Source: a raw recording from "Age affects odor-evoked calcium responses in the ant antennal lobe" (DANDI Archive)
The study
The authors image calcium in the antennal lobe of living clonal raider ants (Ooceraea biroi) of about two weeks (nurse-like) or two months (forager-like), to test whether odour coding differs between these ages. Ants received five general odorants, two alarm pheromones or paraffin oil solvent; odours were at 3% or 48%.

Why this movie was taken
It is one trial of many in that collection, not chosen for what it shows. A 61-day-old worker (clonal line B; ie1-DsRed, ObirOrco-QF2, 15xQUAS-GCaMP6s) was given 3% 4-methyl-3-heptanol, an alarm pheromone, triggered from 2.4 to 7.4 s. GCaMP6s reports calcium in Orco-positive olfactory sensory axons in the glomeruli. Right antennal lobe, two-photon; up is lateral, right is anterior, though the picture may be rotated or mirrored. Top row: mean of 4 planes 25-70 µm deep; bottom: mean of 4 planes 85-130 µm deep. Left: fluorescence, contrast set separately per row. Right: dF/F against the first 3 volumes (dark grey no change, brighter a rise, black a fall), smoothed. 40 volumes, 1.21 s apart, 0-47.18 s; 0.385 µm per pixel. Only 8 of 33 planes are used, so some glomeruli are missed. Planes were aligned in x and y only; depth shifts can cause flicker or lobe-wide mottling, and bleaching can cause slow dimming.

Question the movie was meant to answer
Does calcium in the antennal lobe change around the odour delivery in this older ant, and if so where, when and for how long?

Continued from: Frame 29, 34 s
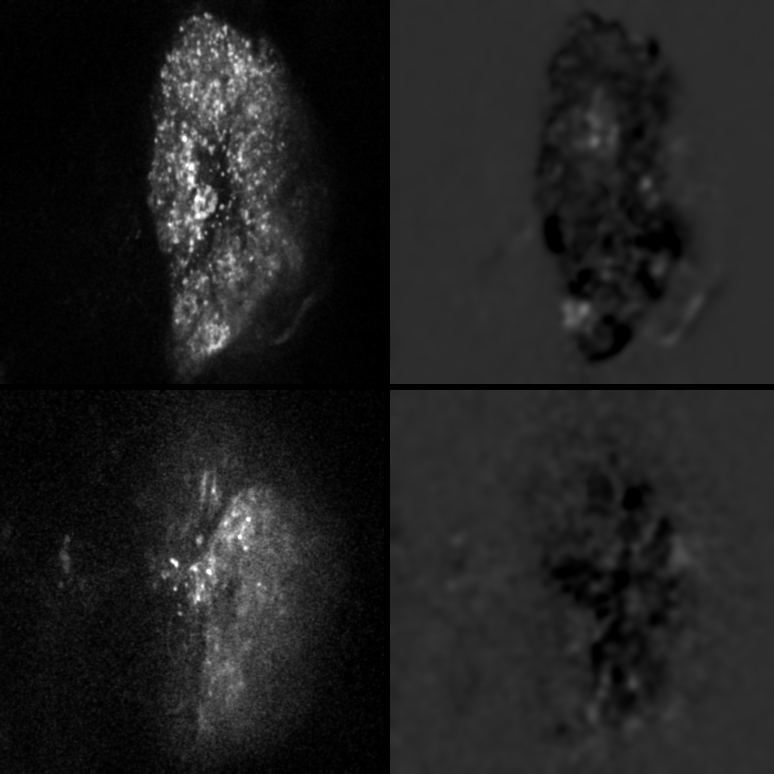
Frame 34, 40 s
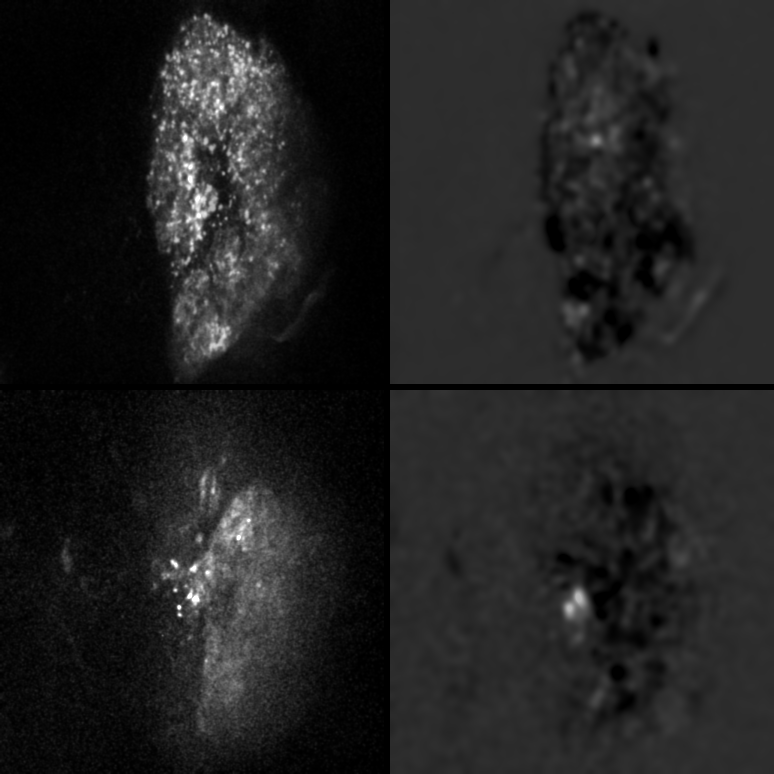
A few Orco-positive puncta in the deep lobe have probably gained calcium spontaneously, but at 30 s or more after the pulse this cannot be a direct response to 4-methyl-3-heptanol. Two or three puncta at the edge of the bright deep group, faint or indistinct at 34 s, brighten at 38 s, and dF/F there climbs over the next two volumes to about 60%. One of them, dim in every earlier volume, at least doubles in a single step, while another only a few micrometres away, near the small spot of 15-19 s, does not share the step. Most nearby puncta and neuropil stay below baseline, so this is not a lobe-wide recovery. A burst of firing in one group of axons fits this well. Whether these puncta are terminals or axon bundles is uncertain.

Movement is not excluded. By 40 s the elongated profiles look different and the superficial rounded cluster loses its ring-like form, and puncta this small could brighten by entering an imaged plane. But none of the earlier excursions, including the larger one at 22-23 s, made them this bright. Decay in place, with the surrounding structure unchanged, would favour calcium.

The superficial bright point persists at 24-31% above baseline with a faint halo, keeping spontaneous activity possible there too.

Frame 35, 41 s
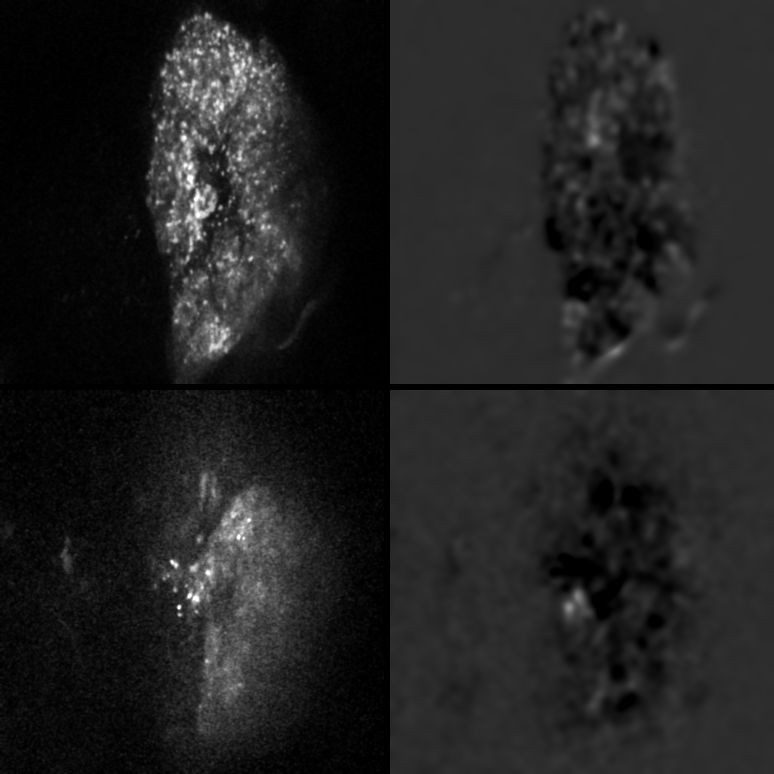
The antennal lobe is probably shifting again at both depths, and this accounts for most of the fading in the few deep puncta that brightened by 40 s, but not for the brightness they keep. They lose roughly a sixth of their fluorescence within one volume without changing place, while the neighbouring puncta and elongated profiles lose about a tenth and blur. Such a shared loss is better explained by the tissue leaving the imaged planes together than by calcium clearance, so it does not meet my test for calcium decay. The puncta nevertheless stay about 30-35% above baseline while their neighbours sink well below it, so a maintained calcium rise remains possible beneath the movement.

In the superficial lobe, the rounded cluster becomes ring-like again, the strand changes shape and position, and a thin rise appears along the border of the tapered end, as if that edge had moved outward. Dips spread around the dark core, and the rise beyond it looks like a streak around the persistent bright point. About 34 s after the pulse, none of this can be assigned to 4-methyl-3-heptanol.

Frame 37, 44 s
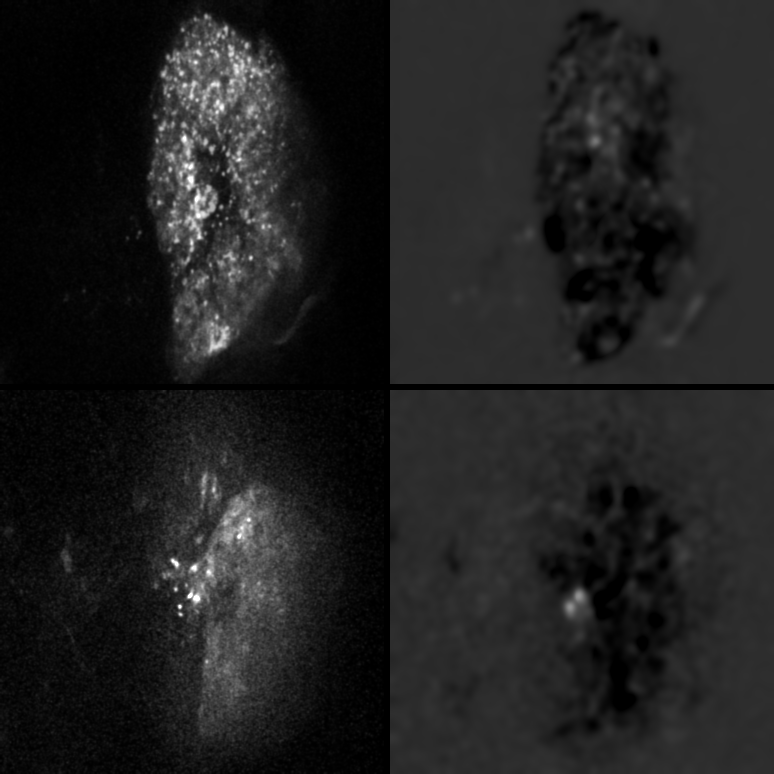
The antennal lobe is probably still rocking through the imaged planes about 36 s after the pulse, and the brightness of the few deep puncta rocks with it on top of a rise that does not go away. That rise fades to 42 s, then rebounds in one volume at the same place. The neighbouring bright puncta and elongated profiles follow the same course, faint at 42 s and sharper at 44 s, while the neuropil beyond the puncta dims and loses detail. A second burst of axon firing could brighten the puncta, but would not also sharpen the profiles, so the dip and rebound are probably movement. Even at the 42 s low, however, the puncta remain above baseline while everything around them is below it. Sustained calcium, or a lasting change in which structures lie in the planes, must explain that difference.

In the superficial lobe, the thin rise along the tapered end's border weakens and is gone by 44 s, leaving a dark ring around one small brighter point, and the strand fades and returns. This supports my reading at 41 s that the edge had moved outward. The bright point beyond the dark core dips but stays about 20% above baseline as the streak around it weakens, and no glomerulus shows input attributable to 4-methyl-3-heptanol.

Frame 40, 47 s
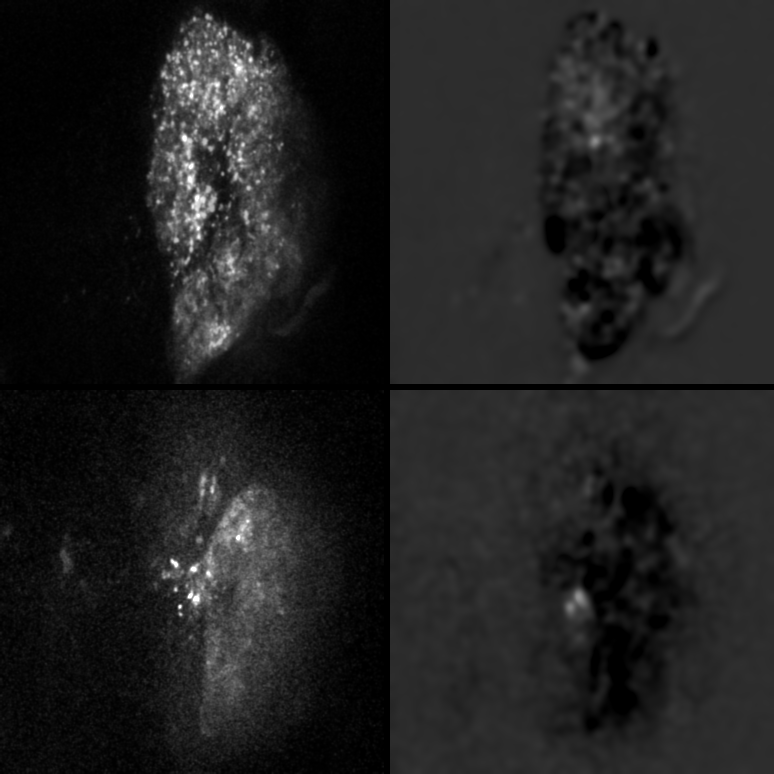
The sensory axons reach the end of the trial, about 40 s after the pulse, without a glomerular rise attributable to 4-methyl-3-heptanol. The superficial lobe still seems to be shifting: its tapered end changes from a dark ring around a brighter point to a dark crescent hugging the tip, with a small rise just outside, and by 47 s its rounded cluster has lost its ring-like form.

The few deep puncta hold their rise steadily in place, about 30-40% above baseline, while the neuropil beyond them ends about 20% below. A plateau of this kind needs sustained firing if it is calcium; otherwise these puncta must now rest closer to the imaged planes than at baseline.

The diffuse superficial rise broadens around its persistent bright point, which is still about 30% above baseline. Sustained firing could do this, but so could slow drift, and its onset near 28 s is too late for a direct response. The compact flank patch that had faded by 13 s never recovers.

This one low-concentration trial does not show that the older ant failed to detect the pheromone, because movement or unsampled planes could hide sparse input.

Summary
Orco-positive sensory axons carry odour signals from the antenna to the glomeruli, where GCaMP6s reports calcium in their terminals. In clean air, superficial terminals were densely packed, while the deep lobe held sparse bright puncta and elongated profiles; the superficial lobe was already shifting before the trigger. From 2.4 to 7.4 s, the pheromone pulse produced no sustained, glomerulus-shaped rise. At 4 s the deep neuropil fell along its border as a strip beside it rose, and by 7 s both depths showed mixed dips.

Afterwards the lobe probably kept shifting through the imaged planes. Deep structures dimmed from 8 s to a low at 13 s; the profiles nearly recovered by 17 s, the puncta only partly. At 22-24 s fine fibres appeared in a brightened border strip, which shrank by 30 s, and the deep puncta fell again at 34 s. A compact superficial bright point appeared at 28-29 s, later with a diffuse halo, and a few deep puncta brightened abruptly at 38 s. Both lasted to 47 s, too late for direct odour responses. A compact flank patch that began fading before the odour stayed dark. Deep neuropil ended about 20% below baseline, probably through displacement plus some bleaching.

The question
Partly. Fluorescence changes around delivery, but I cannot assign any change to 4-methyl-3-heptanol. The main changes are the border fall and adjoining rise at 4 s, the brief rise of about 15% among deep puncta and elongated profiles that was gone by 7 s, and the small tapered-end rise at 6-7 s beside a dark crescent. Each accompanies altered structure or displaced edges, or began before the trigger. The strongest rises, at 38-47 s, come long after the pulse.

Other recordings in the collection show what to expect. A second trial of the same odour in this ant also lacked a sustained rise during the pulse. In another older ant, 48% isopropanol raised several glomerulus-sized superficial patches from about 5 s, by 40-60% and in fixed places, so this kind of imaging can reveal strong input. Two other older ants given 3% 4-methyl-3-heptanol showed a deep rise near the lateral end from about 6 s, although their signals fluctuate; the roughly corresponding profiles here peaked at only 15% and at 4 s. The movie therefore argues against a large, lasting activation in the sampled planes. It cannot exclude weak or sparse input to a few glomeruli, and one trial says nothing about ageing.

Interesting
1. Two or three deep puncta brighten at 38 s and hold a rise to the end, while a punctum a few micrometres away does not share the step and most neighbours stay below baseline. They dip and rebound with the tissue at 42-44 s, but no earlier excursion had made them so bright. I favour spontaneous calcium, with low to moderate confidence, over structures settling into the planes. In the same ant's ethylpyrazine trial, most of the lobe brightened within one volume at about 27 s, some 19 s after the odour, so large late events can occur. The DsRed signal, if it marks stable structure here, or finer depth sampling with three-dimensional alignment could separate these, as could solvent trials.

2. The bright point between the upper superficial lobe and the dark core lasts from 28 to 47 s through several shifts of nearby structures. It could be slow spontaneous or state-dependent input, with low confidence, because its gradual growth follows the slow drift of the rest of the superficial lobe. Longer no-odour recordings, and silencing or removing the antenna, would test whether it needs axon firing.

3. A compact patch on the superficial flank, about 8 by 13 µm, declines from the first volumes and stays 15-20% below baseline from about 10 s to the end, with its outline in place. Lower tonic firing in one axon group is possible, but lasting displacement is likelier at this edge, because its decline tracks the drift of the surrounding lobe. Repeated trials with depth correction would show whether it follows odour or position.

